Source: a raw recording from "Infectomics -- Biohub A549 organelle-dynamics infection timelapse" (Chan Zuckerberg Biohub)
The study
Live A549 human lung adenocarcinoma cells carrying fluorescent reporters were imaged in 3D over time on Mantis, a combined label-free and light-sheet microscope. With this marker pair there are three conditions: uninfected (no virus or vehicle; well B2), dengue virus at MOI 5 (B3) and Zika virus at MOI 5 (B4), 81 fields each.

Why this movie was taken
It is one of many fields collected to record cell and organelle dynamics under infection; it was not chosen for what it shows and may be uneventful. This is a Zika field, well B4. Left: fluorescence, green = CAAX-mScarlet (plasma membrane), magenta = H2B-IFP (nucleus). Right: label-free phase of the same field, one plane. No channel reports which cells are infected. There are 11 frames, 120 min apart, from 5 h to 25 h after infection (taking the archive's 'hours post perturbation' as the first frame); 0.260 µm per pixel. Fluorescence is a projection that may miss part of the cells' depth, shown at gamma 0.7 and fixed contrast; the brightest parts can saturate. Bleaching, drift and focus are uncorrected. Fields of one well can overlap, so they are not independent replicates.

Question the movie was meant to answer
What, if anything, changes in the cells' shape, membrane, nuclei, number and phase appearance between 5 h and 25 h after Zika virus infection, and does it differ from uninfected and dengue fields?

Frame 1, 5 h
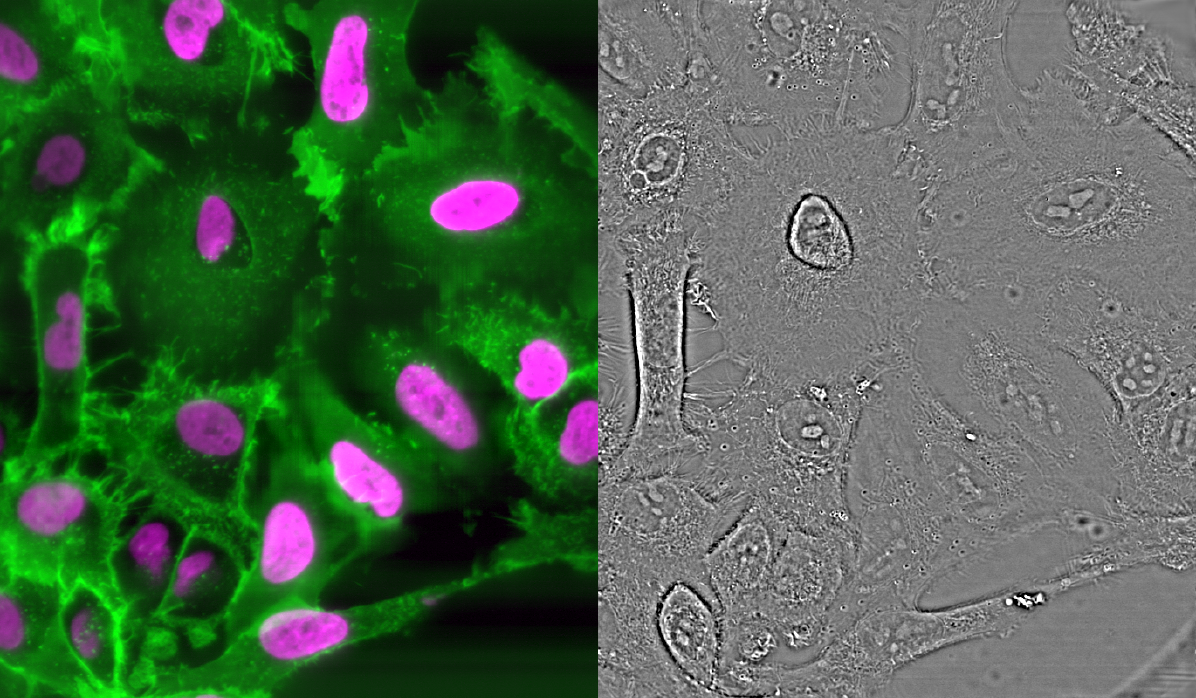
These are A549 cells, a human lung adenocarcinoma line that keeps an epithelial habit, spreading flat and gripping the substrate and its neighbours. CAAX-mScarlet is anchored by its lipid tail in the inner leaflet of the plasma membrane, so it outlines ruffles, protrusions and cell borders; H2B-IFP sits in nucleosomes and reports chromatin. Zika is known to enter by endocytosis and replicate on remodelled ER membranes. By 5 h, translation and early RNA synthesis are probably under way in infected cells, with most virion release still ahead. The movie asks whether that hidden work eventually changes adhesion, shape, nuclei or survival. Neither marker identifies infected cells.

The population currently looks mostly healthy. Its roughly twenty nuclei are in interphase, smooth or gently lobed, with nucleoli visible in phase and no mitotic figures. Most cells are thinly spread with fringes of fine protrusions, and they leave open substrate toward the lower right. A narrow cell at the left is tethered by thin fibres, probably retraction fibres. The broad central cell has a sharply refractile rim around its nuclear region. A cell near the upper left has a round body about 4 µm wide against its nucleus; it carries faint H2B well above the cytoplasm, so it is probably a micronucleus or nuclear bud rather than a vacuole. Both could be ordinary variation in a tumour line this early, so neither can be assigned to Zika.

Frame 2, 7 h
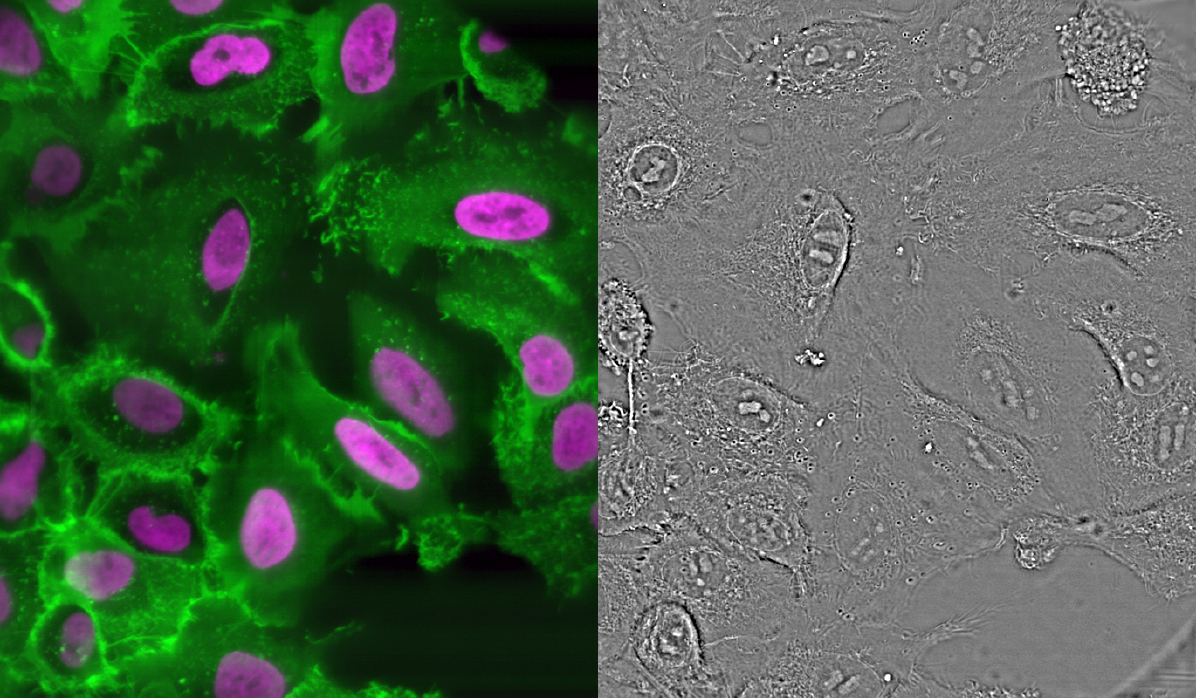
The cells are remodelling their adhesions and edges, and most changes look like ordinary migration. The long process that crossed the open substrate at lower right is gone. A ruffled membrane knob now ends the neighbouring cell there, so its attachment probably released and actomyosin tension reeled it in. The narrow tethered cell at the left seems to have shortened into a compact, granular body with a trailing strand, consistent with its fibres having been retraction fibres.

The central cell has lost most of its refractile rim and become spindle-shaped with clear nucleoli, so that sign now looks transient. The small body beside the upper-left nucleus remains and still carries faint H2B, as a micronucleus would. At lower left, two small abutting H2B bodies on either side of a CAAX line have given way to one indented nucleus; either one folded nucleus has opened out, or one of two cells has been lost or displaced.

At upper right, a cell has rounded into a coarsely granular mass with only a small, dim patch of H2B. It is probably detaching or dying, though its nucleus may lie partly outside the projection. Other nuclei remain interphase. Isolated rounding this early cannot be assigned to Zika.

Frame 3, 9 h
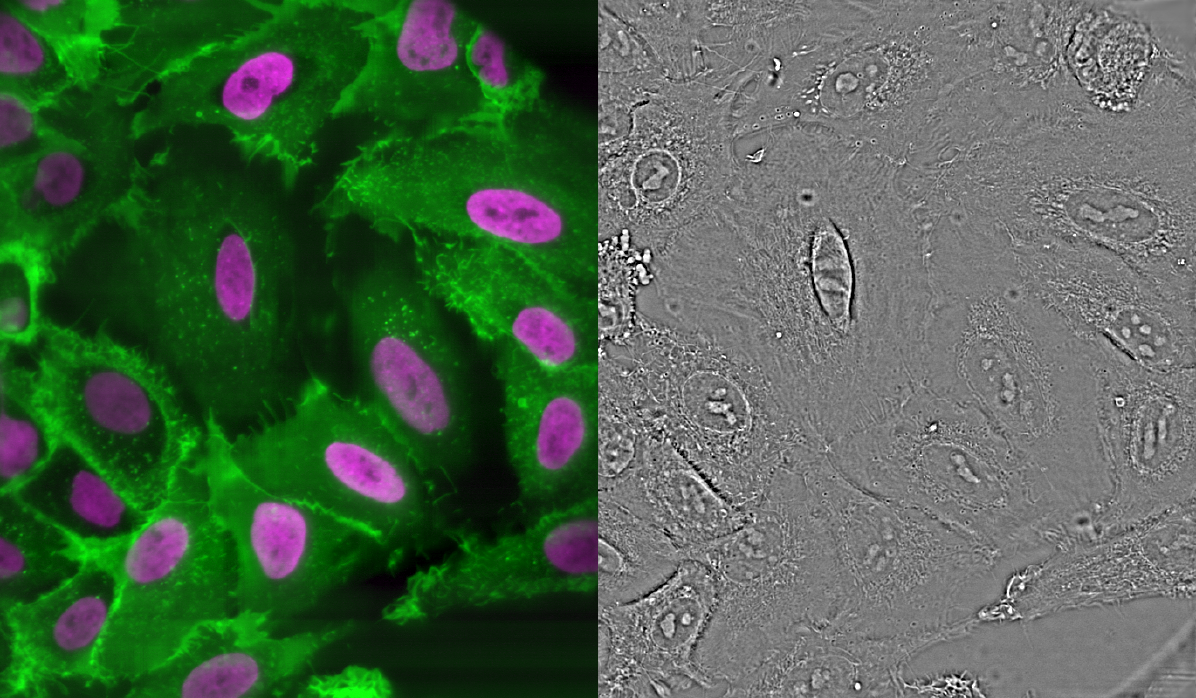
The cells are still migrating, and several that looked retracted are spreading again. At lower right, the cell that ended in a knob now lies along the open substrate as a tapered body with a ruffled tip, consistent with renewed adhesion and actin-driven protrusion. The cell above and left of it has pulled back its broad process, leaving fine spikes along that edge, probably retraction fibres. At lower left, two neighbours slide past each other, each carrying its nucleus 16 to 18 µm in opposite directions, and the indented nucleus fills out, suggesting that local squeezing eased.

The granular upper-right cell has partly flattened and shows a clear H2B-filled nucleus, so my earlier suggestion of death now looks less likely. The central cell's refractile nuclear rim has returned around a narrower nucleus, so its loss was temporary; cytoskeletal compression or thickening could explain it. The compact left-edge cell remains contracted, with a rough, bleb-like surface, possibly stressed.

No mitosis or chromatin condensation is visible, and no change is attributable to Zika.

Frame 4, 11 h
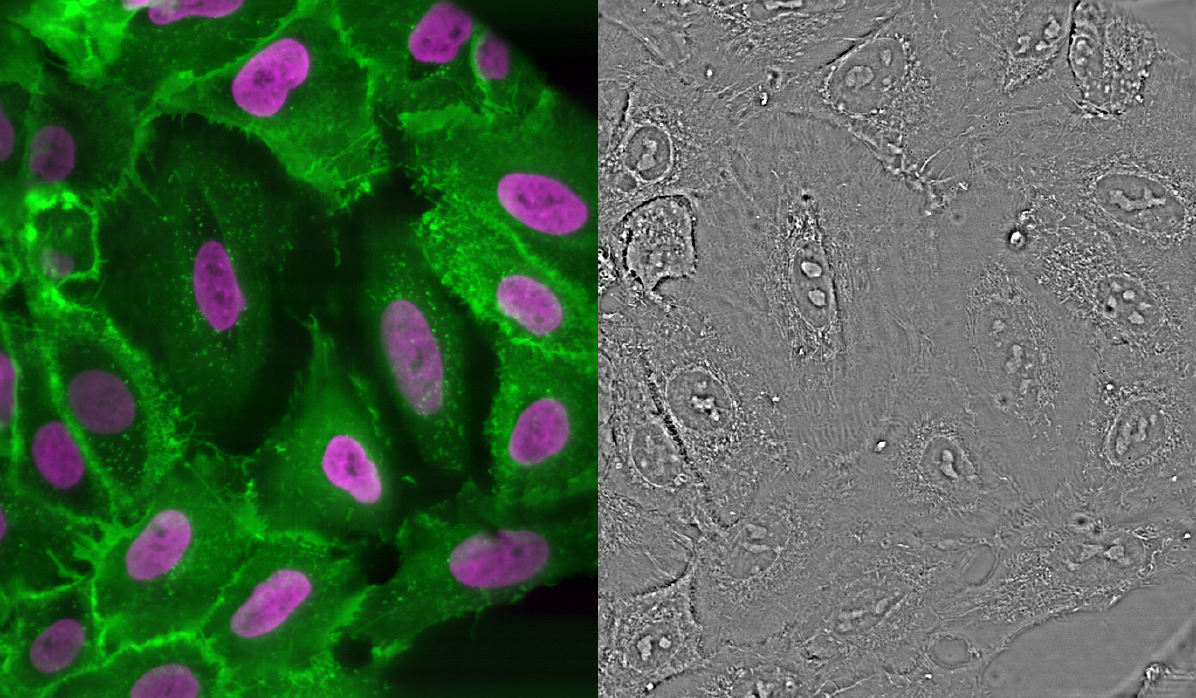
Migration continues, and it is closing the open substrate. At lower right, the cell with the ruffled tip has carried its nucleus at least 20 µm forward and spread against its neighbours, leaving only small rounded gaps between them. This confirms that its earlier retraction was reversible. The two cells beside it have parted: one has moved downward with a longer nucleus, while the other has drawn out a tapered process from a narrower body, and its nucleus is now indented. Actomyosin pulling on these nuclei through the cytoskeleton probably explains their changed shapes.

The central cell has again lost its refractile rim, which favours reversible changes in thickness or tension over progressive damage. The compact left-edge cell is less blebbed and has shifted inward, but it stays granular with dim H2B, so its health is uncertain. The pale cell right of centre shows slightly more CAAX-positive puncta around its nucleus, probably endosomal membrane or small surface folds, a change small enough to be ordinary turnover or focus.

The nuclei show no mitosis or condensation, and nothing here points specifically to Zika.

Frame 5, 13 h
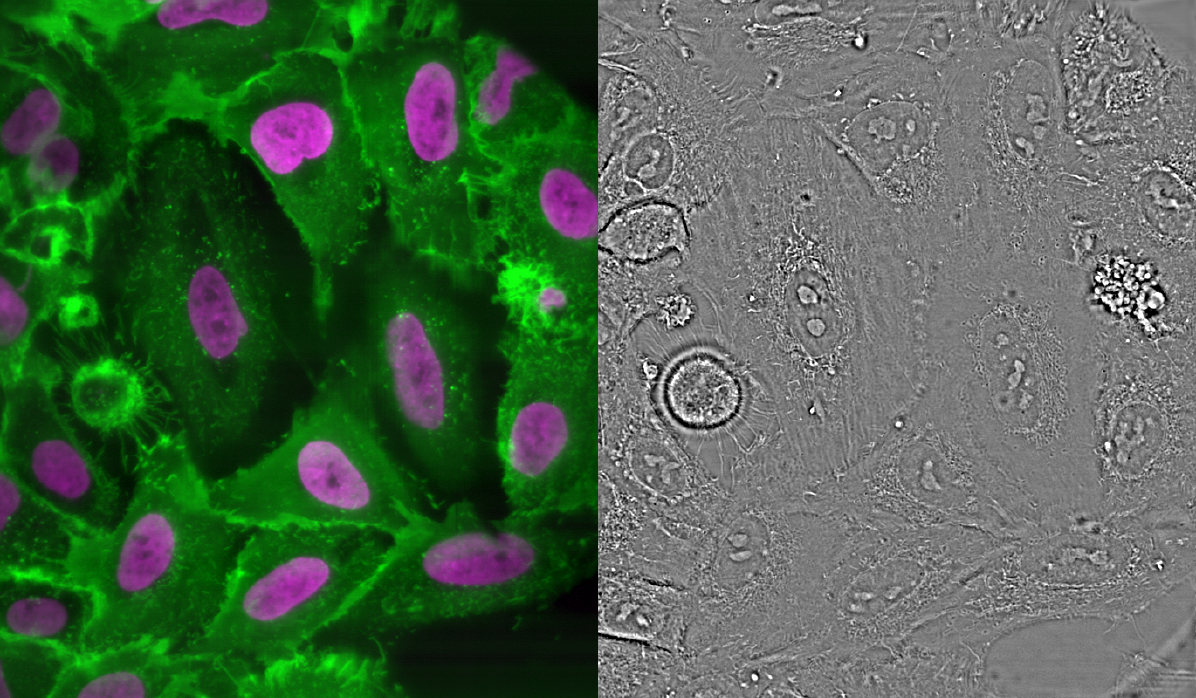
The first convincing cell death has occurred, while most neighbours keep migrating. A right-hand cell, well spread with a smooth nucleus at 11 h, has collapsed into a grape-like cluster of refractile blebs with only a small H2B patch. This fits apoptosis, in which caspases activate actomyosin blebbing and chromatin shrinks.

At lower left, the cell with the large, dim nucleus has rounded into a smooth sphere held by radiating retraction fibres. That favours mitotic entry, but with H2B missing, probably because the chromatin sits above the projected depth, detachment or death remains possible. The compact left-edge cell has become a smooth oval without clear H2B, and a small blebbed body nearby could be a fragment of a dying cell.

Two upper cells have advanced toward the centre, one extending a tapered process. The central and pale cells remain well spread. One death cannot be assigned to Zika without knowing which cells are infected.

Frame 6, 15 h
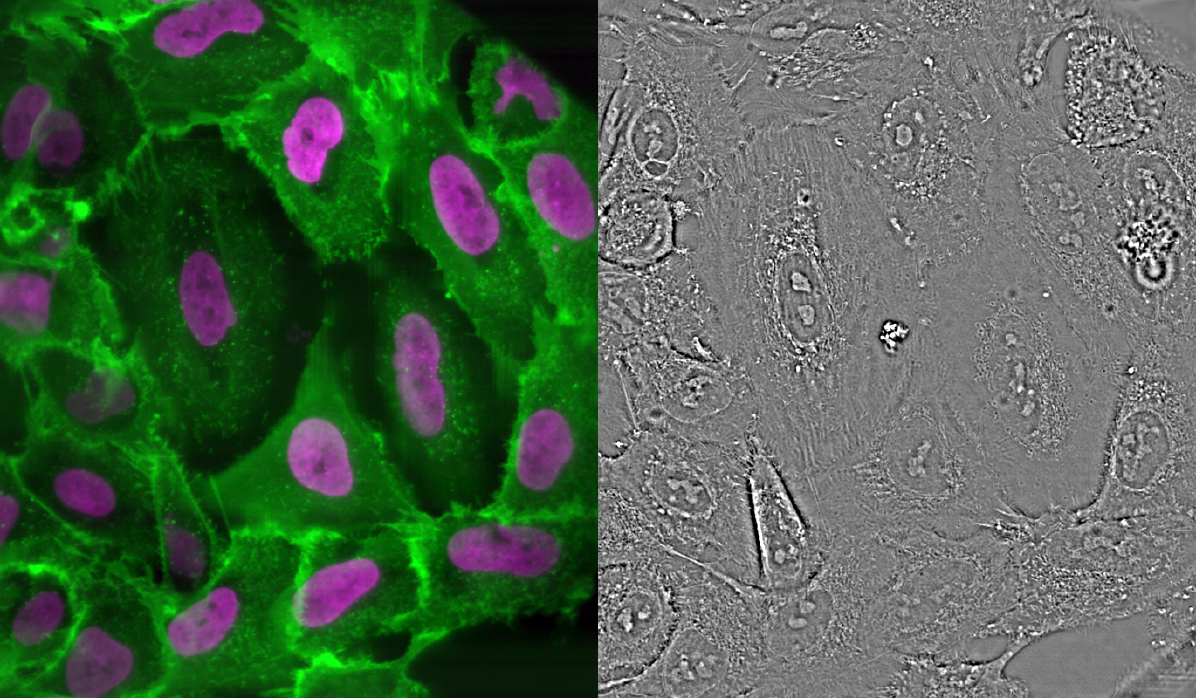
The rounded lower-left cell has probably divided, so detachment or death now looks less likely. In its place lie two smaller cells with similarly dim H2B: one is flattening where the sphere stood, and the other is a refractile wedge roughly 45 µm away. Division itself fell between frames, but each nucleus holds somewhat under half the H2B signal of the one dim-H2B parent at 11 h, which fits daughters respreading after mitosis. The compact left-edge cell again shows a small, dim nucleus, so its missing H2B at 13 h was probably a depth effect rather than death.

The dying right-hand cell has lost its CAAX-bright mass and all but specks of H2B, and a smaller blebbed remnant overlies a neighbour's nucleus. An adjacent cell has moved its nucleus about 25 µm toward the vacated area and spread there. A new refractile cluster with faint H2B near the centre is probably an apoptotic fragment of unknown origin.

The upper central cell has withdrawn its tapered process into a blunt, ruffled edge, and its nucleus is more lobed. The granular upper-right cell has contracted again around a horseshoe-shaped nucleus. In other studies of Zika-infected A549 cells, replication vesicles cluster on one side of the nucleus (PMC13288479) and might press on it, but this cell looked abnormal by 7 h, so stress or crowding could also explain the shape.

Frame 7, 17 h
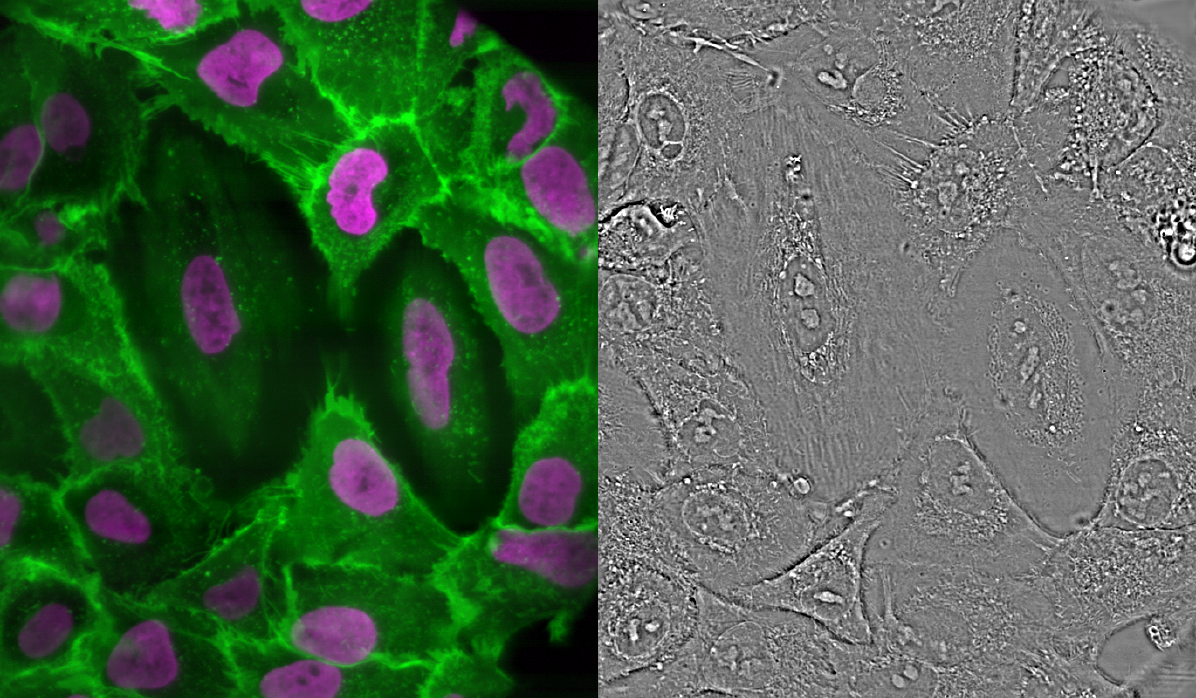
The upper central cell is migrating between its neighbours: its nucleus has advanced roughly 18 µm, with taut retraction fibres left along one side and a new tapered process pushed between the two broad pale cells. Its lobed nucleus is now kidney-shaped. The upper-right horseshoe nucleus has opened into a crescent, and the broad cell above the central pale cell has a granular, rounded zone beside its notched nucleus. A Golgi-centrosome region, migration forces or a Zika replication compartment could each indent a nucleus; these markers cannot separate them.

The refractile wedge at lower left has spread into a three-pronged, flatter cell, while its presumed sister also remains flat with dim H2B. This strengthens the case for division.

The refractile cluster near the centre is gone, probably detached, and the blebbed remnant at right has shifted outward. No new death or mitotic figure is visible, and the pale cells stay well spread, so the field shows no general cytopathic effect.

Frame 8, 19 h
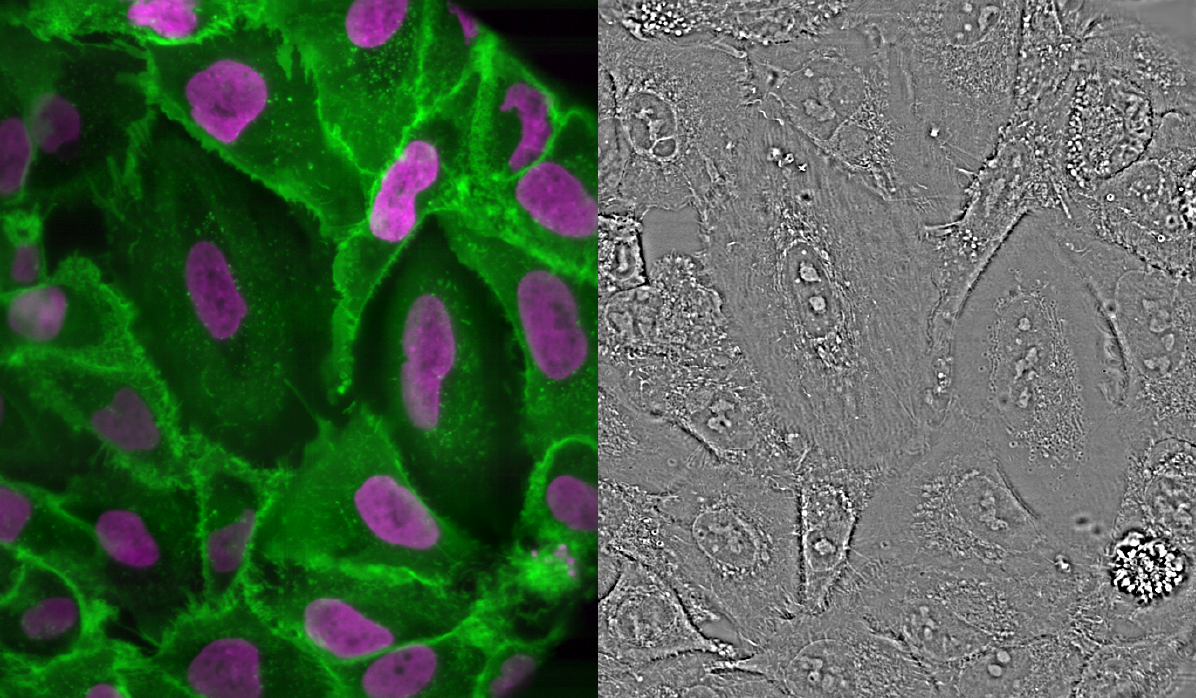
A second cell is probably dying by apoptosis at the lower right: where a granular but spread cell with an intact nucleus lay at 17 h, a refractile ball of blebs now holds several small H2B-positive fragments. Because nearby nuclei have also shifted, its parent cell is uncertain. Two scattered deaths in 14 h could be ordinary turnover or infection.

The upper central cell is being pulled two ways. Its nucleus has shifted about 12 µm sideways, toward the right-hand neighbours, while its process has lengthened by nearly 20 µm between the pale cells, so nucleus and leading edge are not moving together. The presumed daughter with three prongs has narrowed again into an upright wedge.

In the broad cell above the central pale cell, the nucleus has lost its notch although the granular zone beside it remains, favouring a flexible indentation. The upper-right nucleus stays crescent-shaped. Both pale cells keep scattered CAAX-positive puncta and short rods, perhaps endosomal tubules or surface folds, without a clear increase; they remain flat and intact.

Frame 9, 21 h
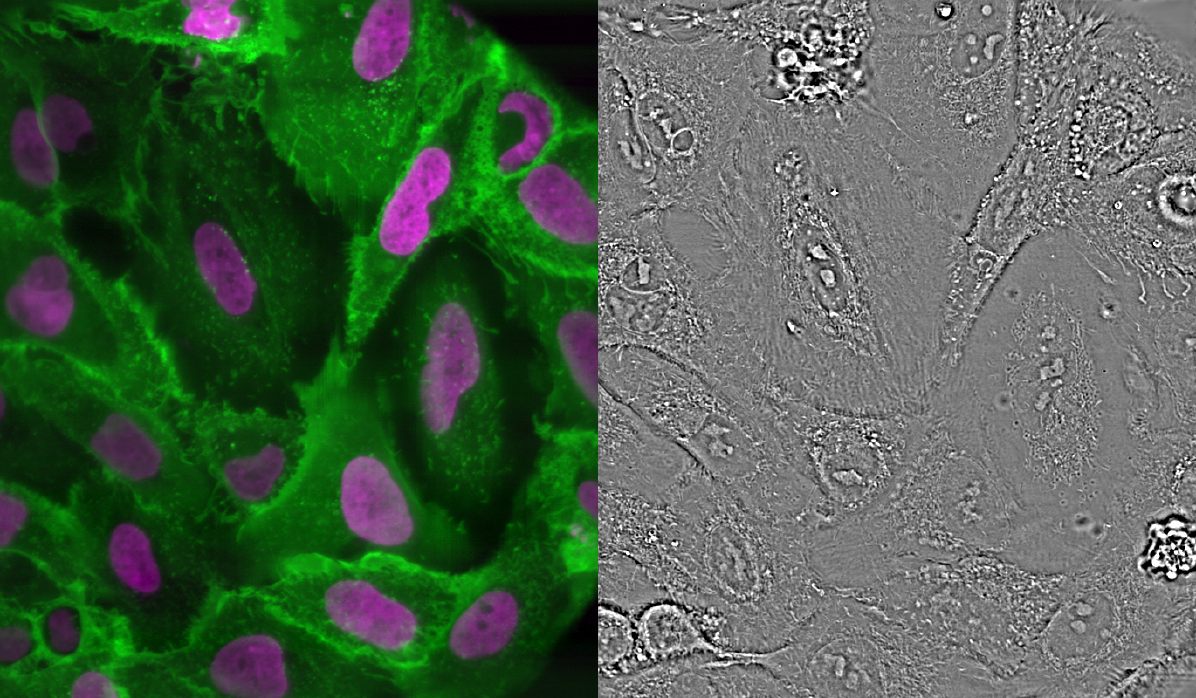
A third cell is probably dying by apoptosis while another divides. At the top, the broad cell above the central pale cell has lost its spread sheet and large nucleus, and a cluster of refractile blebs and tangled membrane strands with only a speck of H2B now lies there. The bright H2B beside it belongs to a neighbour at the field edge, whose equally bright nucleus was already there at 17 and 19 h and has shifted about 12 µm. The adjacent CAAX-bright cell has spread into part of the vacated area, probably because lost contact freed its edge to protrude. The lower-right dying cell has been carried to the field edge and still holds small H2B fragments.

At lower left, one dim nucleus has been replaced by two small ones in abutting, refractile cells. Each carries about 40% of the H2B signal the single nucleus had at 19 h, so this is probably a division completed between frames.

The cell squeezed between the pale cells has withdrawn its process about 10 µm into a broad, spiky wedge. The presumed daughter from the earlier division has respread upward. The upper-right crescent nucleus now curves tightly around a rounded zone. Its persistence makes a stable organelle mass or Zika compartment more plausible, but neither is identified. Deaths are accumulating, yet both pale cells remain flat, so damage is still patchy.

